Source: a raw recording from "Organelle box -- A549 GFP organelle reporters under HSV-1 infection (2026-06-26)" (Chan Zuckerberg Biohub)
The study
Live A549 human lung adenocarcinoma cells, each well carrying one GFP-tagged organelle marker, are left uninfected or infected with mCherry-tagged herpes simplex virus 1 (HSV-1) at MOI 3 and imaged by spinning-disk confocal every 3 h.

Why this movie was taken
It is one of 32 infected fields (wells B4, C4) filmed with the ACTB marker; 9 uninfected fields come from well A4. This field is infected. Top left: GFP-tagged ACTB (actin cytoskeleton), a maximum projection that may not span the cells' whole depth. Top right: label-free phase, reconstructed from brightfield, one plane. Bottom left: the virus's mCherry, which fills infected cells, one plane. Bottom right: Hoechst (DNA), one plane. Seven frames, at 0, 3, 6, 9, 12, 15 and 18 h after virus was added; 0.352 µm per pixel. Cells can move, divide or detach unseen between frames. Fluorescence is shown at fixed contrast with gamma 0.7 and bright parts can saturate; bleaching, drift and focus are not corrected. Fields of one well may overlap and are not independent replicates.

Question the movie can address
Do the actin reporter, cell shape, viral mCherry and nuclear DNA stain change over 18 h after virus is added, and if so when and in which cells?

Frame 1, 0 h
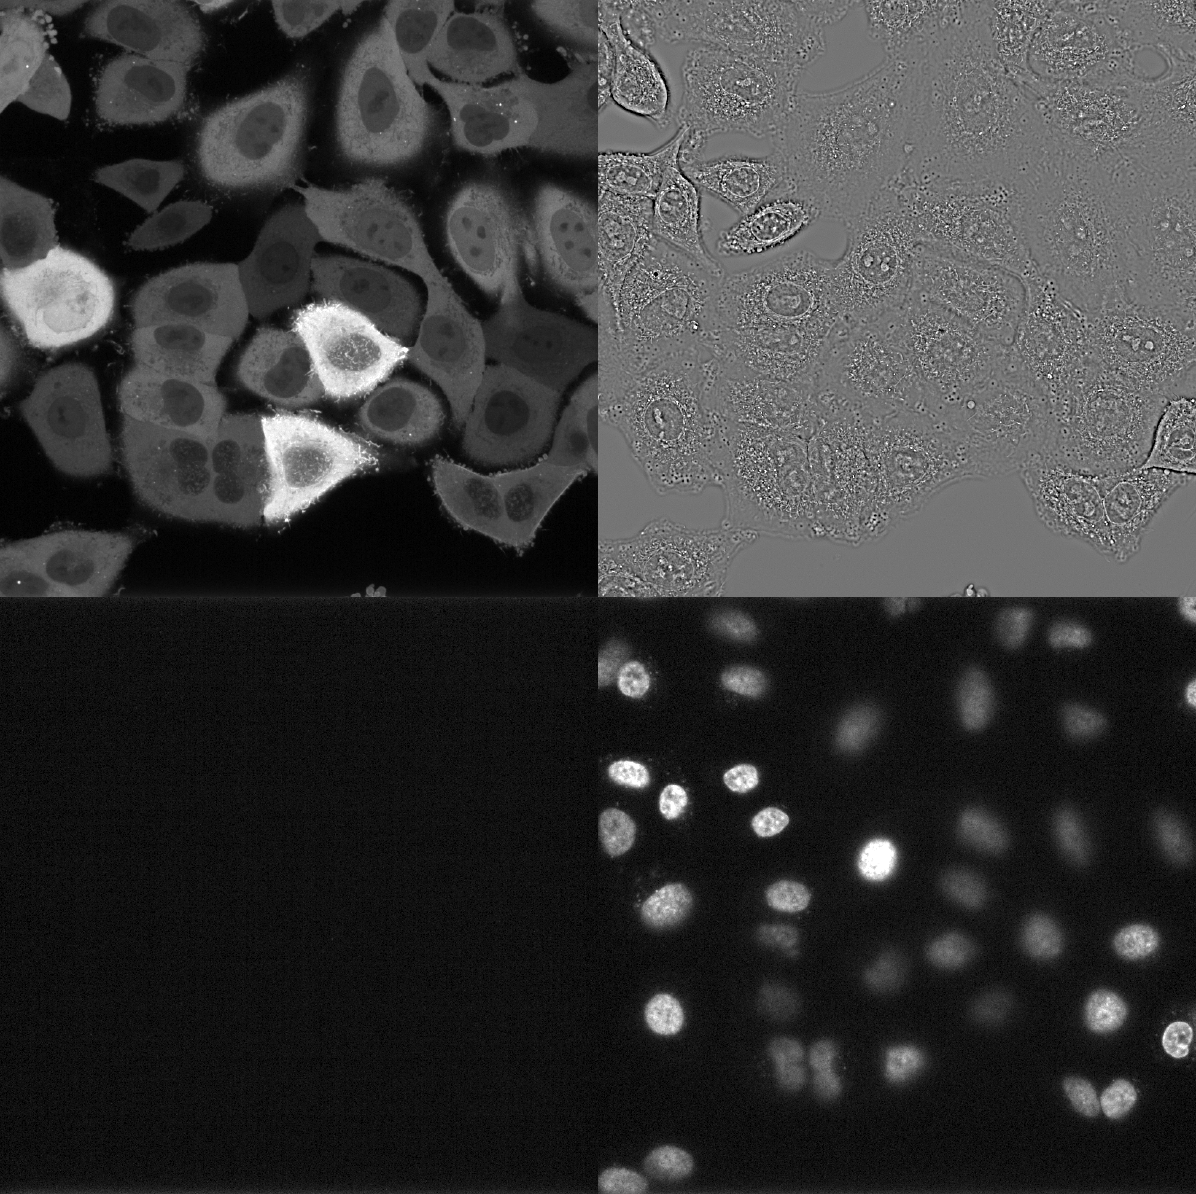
These A549 cells are lung epithelial cells that spread in flat, adherent patches, held in shape by actin. Actin cycles between soluble monomers and filaments, which build the cortex, stress fibres, leading edges and fine surface protrusions. HSV-1 enters, delivers its DNA to the nucleus, and there transcribes, replicates and packages its genome. The experiment asks whether the host's actin, shape and chromatin change as that programme runs, with mCherry reporting viral gene expression.

At 0 h the cells show no sign of infection: mCherry is at background everywhere, as expected before viral genes have had time to be expressed. That does not show which cells have taken up virus. Most cells are well spread, with thin margins, granular cytoplasm around the nucleus and visible nucleoli, while a few on the left are smaller and more compact, with brighter Hoechst. Nuclei are mostly smooth ovals with textured chromatin; one neighbouring pair is lobed, so odd nuclear shapes predate any viral effect.

GFP-ACTB is largely diffuse, probably much of it monomer, and dimmer in most nuclei. Short protrusions fringe many edges. Three cells are far brighter, probably from higher reporter expression, so each cell is best compared with itself.

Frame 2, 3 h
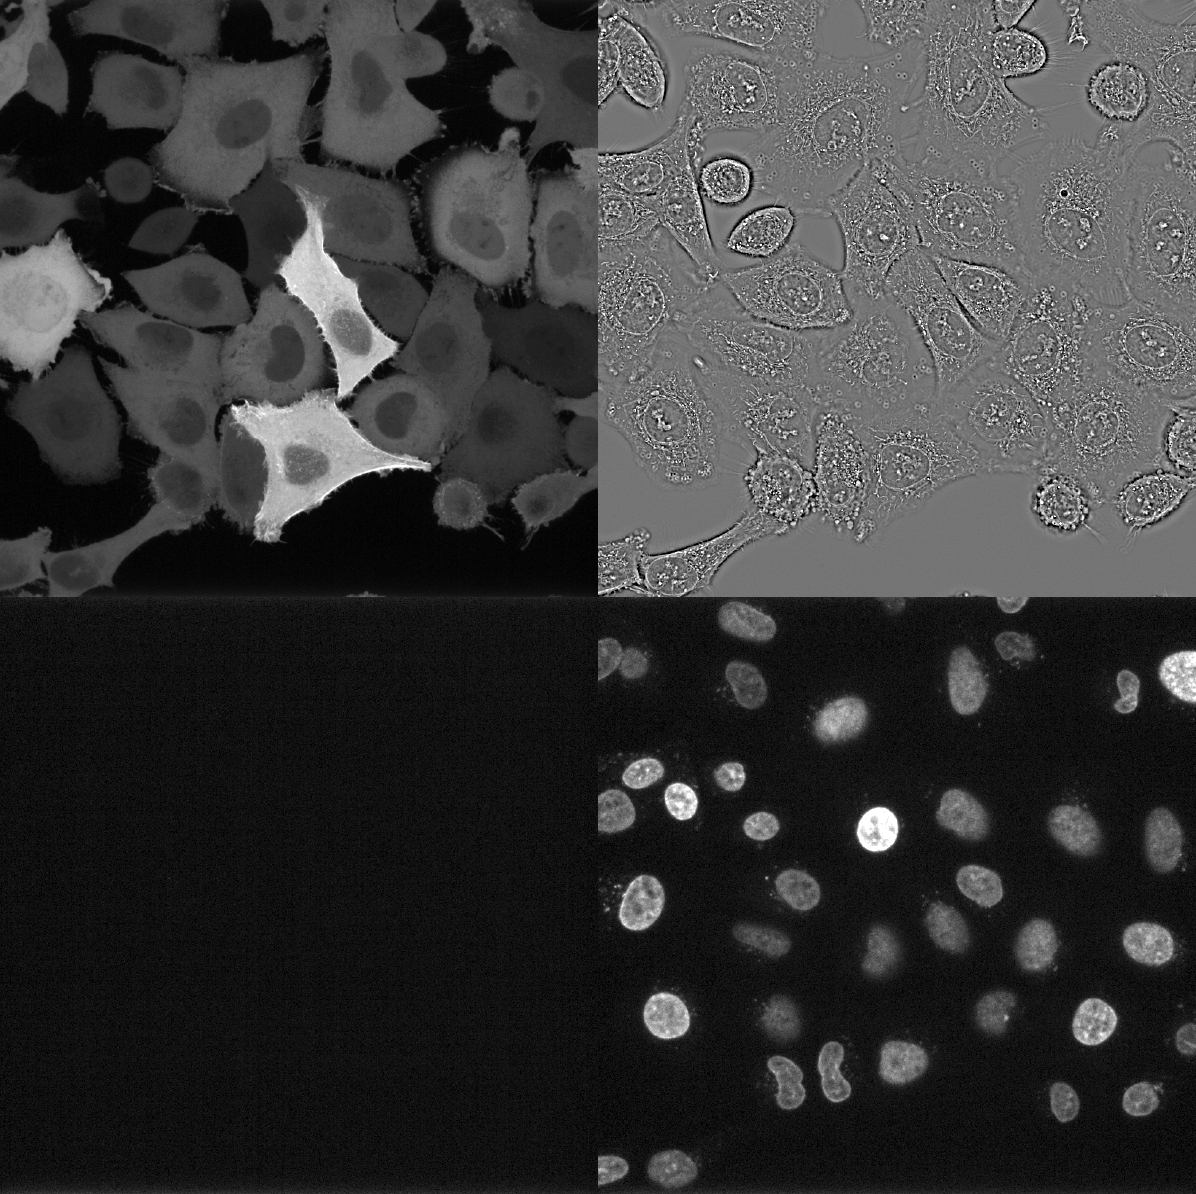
The cells are remodelling their actin and pulling in their margins before any viral mCherry is detectable. Several that were spread at 0 h are now compact or round: the pair at the lower-right edge of the patch has drawn in and separated, and one of them trails thin retraction fibres where it was probably still attached. A small tapered cell on the left has also rounded. Their nuclei show no mitotic chromosome figures, so this looks like contraction or loss of adhesion rather than division.

The response is not uniform. One bright GFP-ACTB cell has elongated, while another has spread and grown a long tapered process, with brighter actin along its concave edge, probably a contractile bundle under tension. Many neighbours stay flat.

Viral entry and early genes can alter actin signalling. Uninfected fields from another well stay flat over the same 3 h, so motility or imaging alone is unlikely to explain the rounding; a factor in the virus inoculum or a well difference remains possible. Background mCherry does not exclude early infection. Nuclear outlines look sharper, probably from focus, so chromatin change cannot be inferred.

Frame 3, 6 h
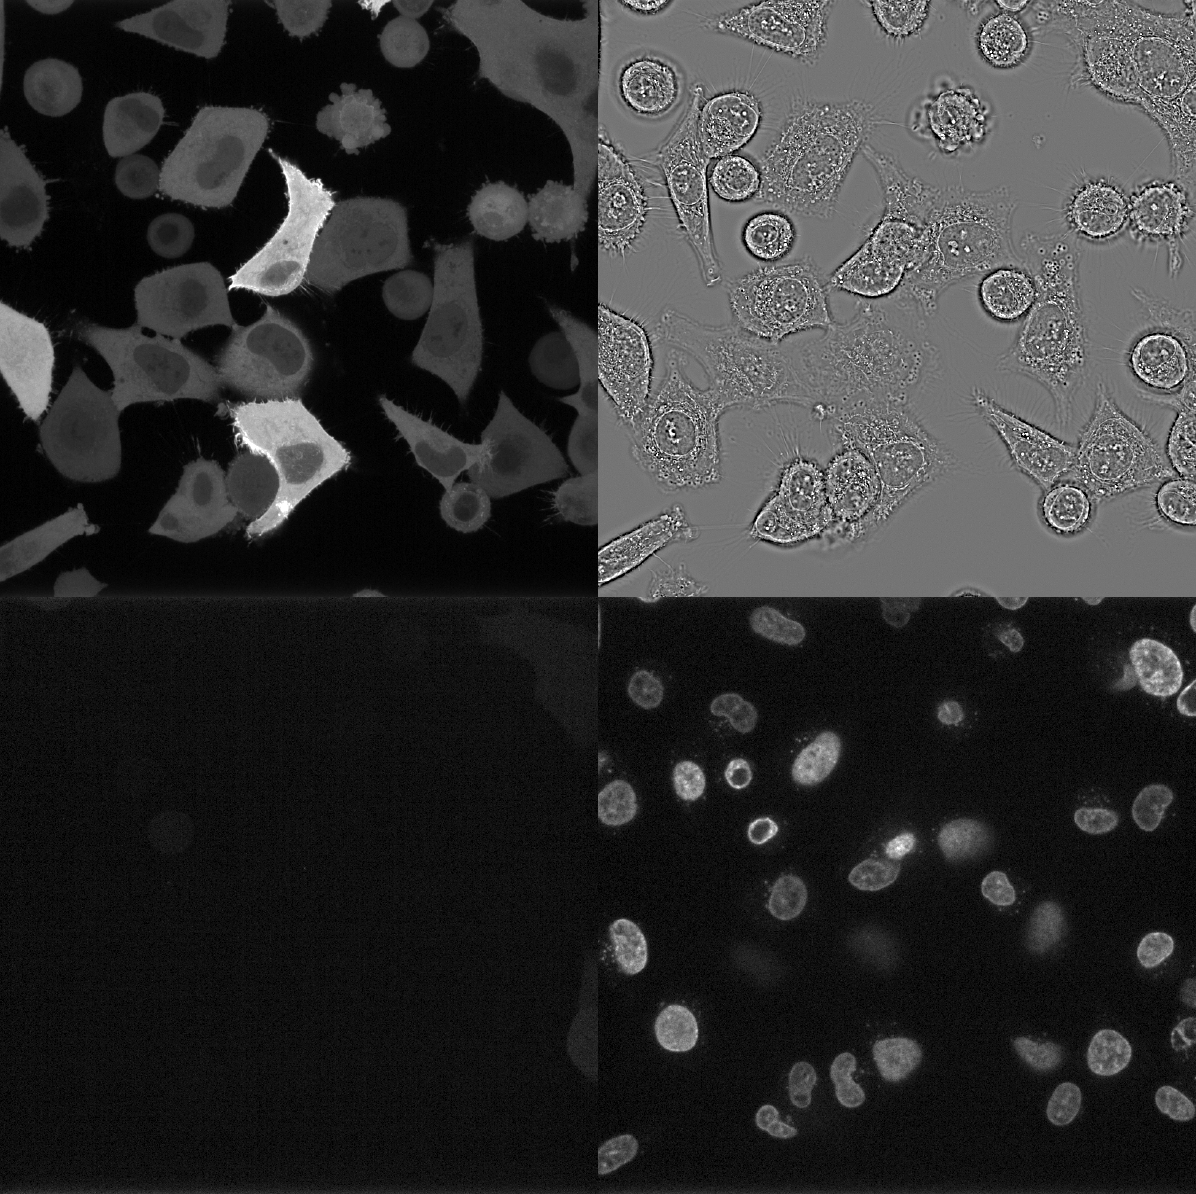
Viral gene expression is now detectable in a few cells, while loss of adhesion spreads more widely. Faint mCherry fills a small rounded cell left of centre, the broad cell at the upper right and one at the lower-right edge. The first was lens-shaped at 3 h; its Hoechst now forms a rim around a dim centre, as in a compact neighbour whose mCherry is only just above background. In other HSV-1 work, growing replication compartments displace host chromatin to the nuclear edge (PMC6832731), which probably explains this, though one plane cannot show viral DNA.

The patch has opened into gaps: cells cover about 45% of the field, down from 73% at 3 h. Two spread cells at the right have become spheres with fine spikes, and a cell near the top is covered in blebs, where membrane has probably detached from a contracting cortex. The bright lower GFP-ACTB cell has withdrawn its long process and gathered actin in its tail.

Rounding and mCherry do not match cell by cell: the broad positive cell stays flat, and many round cells show no signal. Uninfected fields from another well instead keep spreading over these 6 h, so the blank round cells are more likely infected cells with a lagging reporter, or cells responding to the inoculum, than cells rounding spontaneously.

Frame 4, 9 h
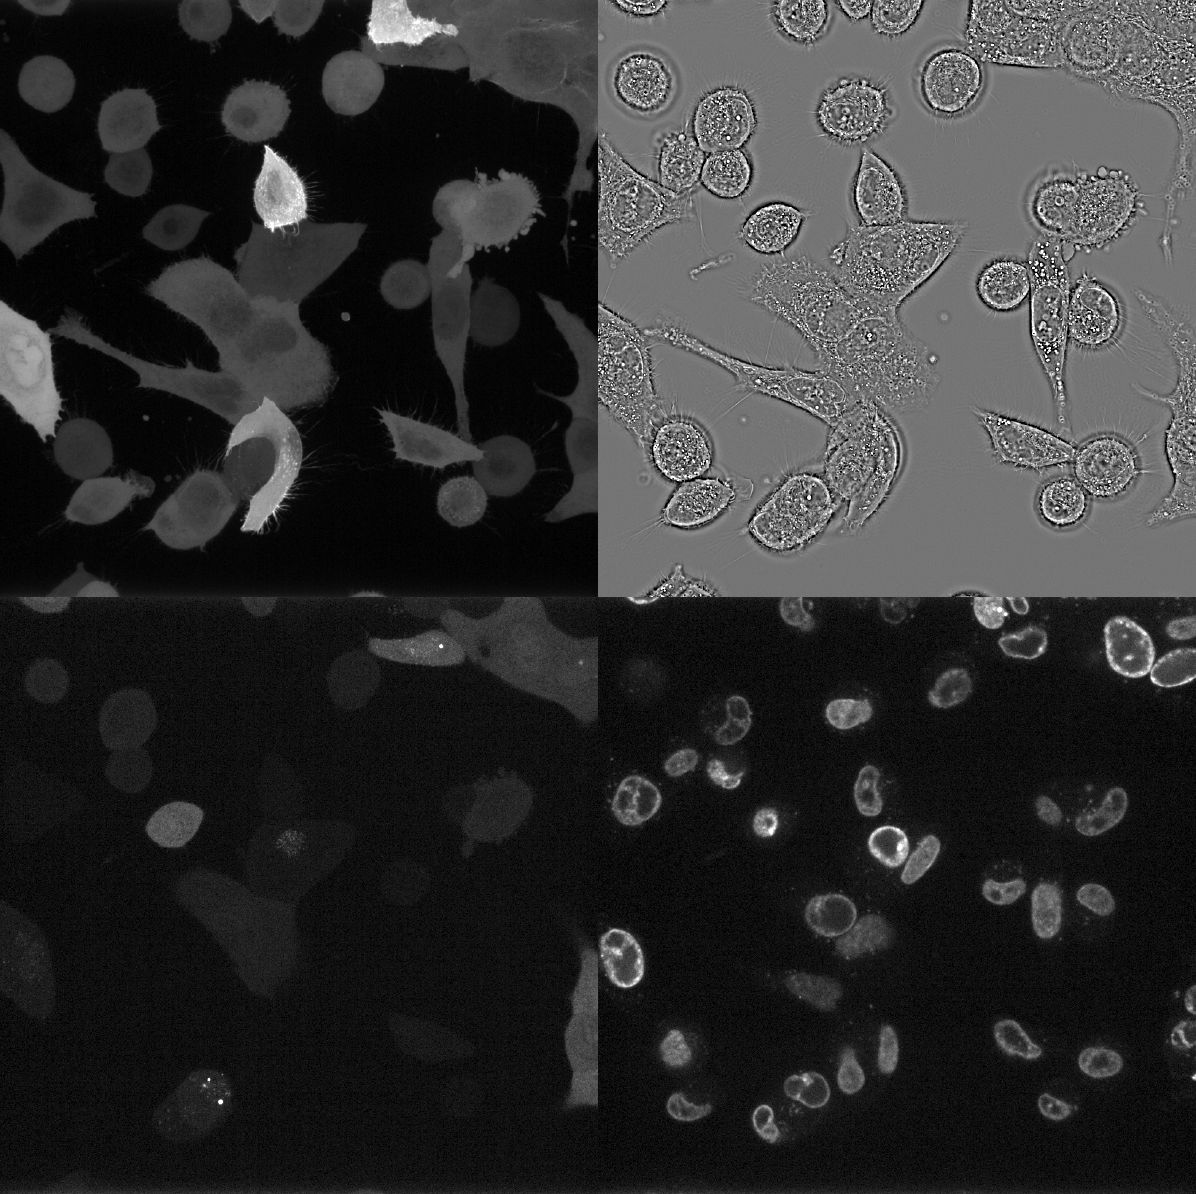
Infection is now widespread and has probably reached viral DNA replication in many cells. mCherry has risen in the cells that were positive at 6 h and appears in many more, including round cells at the left that were blank then, which favours reporter lag for those. Hoechst now outlines many nuclei around dim interiors, even in the flat upper-right cells, so this chromatin change does not require rounding; uninfected nuclei keep even texture at this time. A flat-to-round cell at the lower right has such a dim nuclear centre while its mCherry is still at background. In one central and one lower-left nucleus, mCherry puncta cluster inside the Hoechst rim, perhaps viral protein at replication or assembly sites.

Two central cells have probably fused: at 6 h they were distinct, with a gap and unequal GFP-ACTB, and now their two nuclei lie in one cytoplasm with even GFP-ACTB and mCherry.

The upper bright GFP-ACTB cell has contracted into a spiky teardrop. The lower one has narrowed to a crescent, leaving fine retraction fibres across the ground its long process once occupied. GFP-ACTB is also less excluded from nuclei, including flat ones: typically near-equal to the cytoplasm, against about 0.6 of it at 0 h and in uninfected cells. Actin may be entering nuclei, but projection through thicker cells inflates this.

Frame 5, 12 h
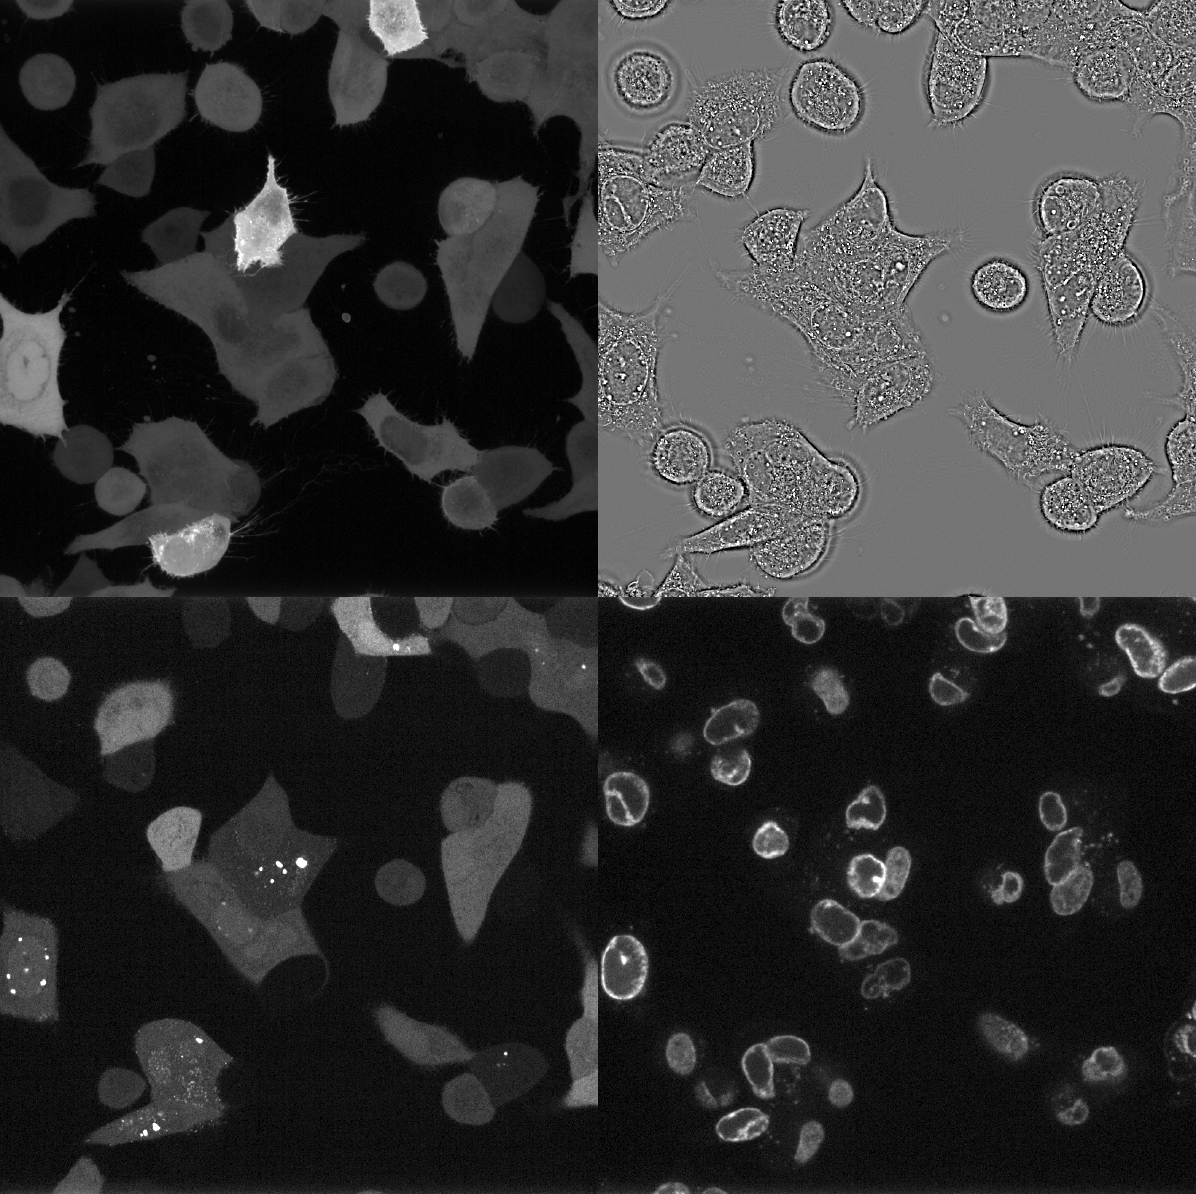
Most cells are now well into viral gene expression, yet many are adhering and spreading again. mCherry has risen across most of the field, and the round cell at the upper left and the small tapered cell have flattened while carrying more of it.

At the right, the blebbing cell and its thin neighbour have given way to one broad wedge with two touching nuclei. At 9 h only the blebbing cell had mCherry; now it is similar at both ends of the wedge, so the two have probably fused. Early rounding and blebbing were therefore not simply death.

Coarse mCherry puncta in the central and left-edge cells lie inside the Hoechst-outlined nuclei, many against the rim, while in the lower-left cells coarse nuclear puncta coexist with finer ones in the cytoplasm. The nuclear ones could be viral assembly sites or protein aggregates; the fine ones could be virus particles in transit or vesicles.

In the left-edge cell, GFP-ACTB fills the dim nuclear interior and is weaker at the Hoechst rim, as expected if actin occupies space that chromatin has left. A lower-right positive cell keeps a dark nucleus, so this is not universal.

The lower bright GFP-ACTB cell has drawn up with almost no mCherry. Its retraction fibres now run as long, wavy threads across the gap it vacated, so actin remodelling still does not track the viral reporter.

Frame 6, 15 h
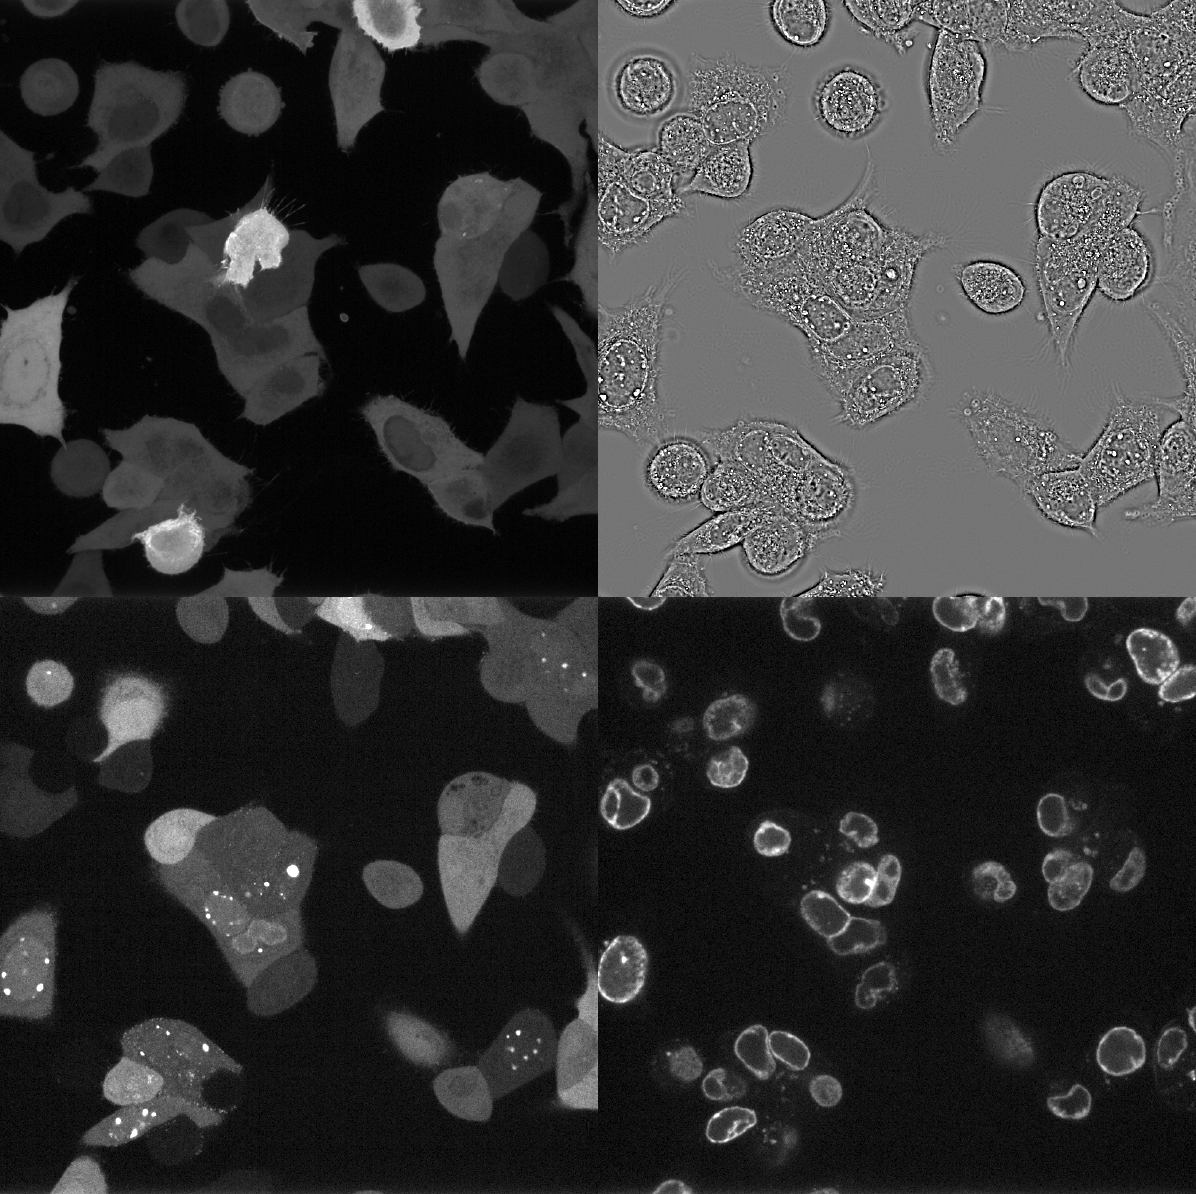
The infection is moving further into its nuclear phase, with viral mCherry now concentrating in nuclei. In the two central nuclei that share one cytoplasm it has become brighter than in that cytoplasm, with puncta along the nuclear edge. The lower-right cell that held one bright punctum at 12 h now has a cluster inside a smooth Hoechst rim. This supports nuclear viral sites in that cell, such as replication or capsid-assembly compartments, but protein aggregates could look similar.

GFP-ACTB is still dimmer in the central nuclei than in their cytoplasm, yet less excluded than at 3–6 h (about 0.7 of the cytoplasm against 0.55–0.6 in the one measured throughout). A partial relaxation of actin's exclusion fits better than general accumulation in nuclei.

The upper part of the central patch, clearly dimmer in mCherry than the lower part at 9 h, is catching up, as it would if cytoplasm were being exchanged or if expression simply started later there.

Adhesion continues to diverge. The lower-right cell has spread flat and the isolated round cell has become lens-shaped, while the lower bright GFP-ACTB cell has rounded fully and only now shows weak mCherry. A blebbing round cell above the centre still lacks mCherry. Beside the upper-right wedge, a positive cell contains enlarging mCherry-free vacuoles, perhaps from membrane stress.

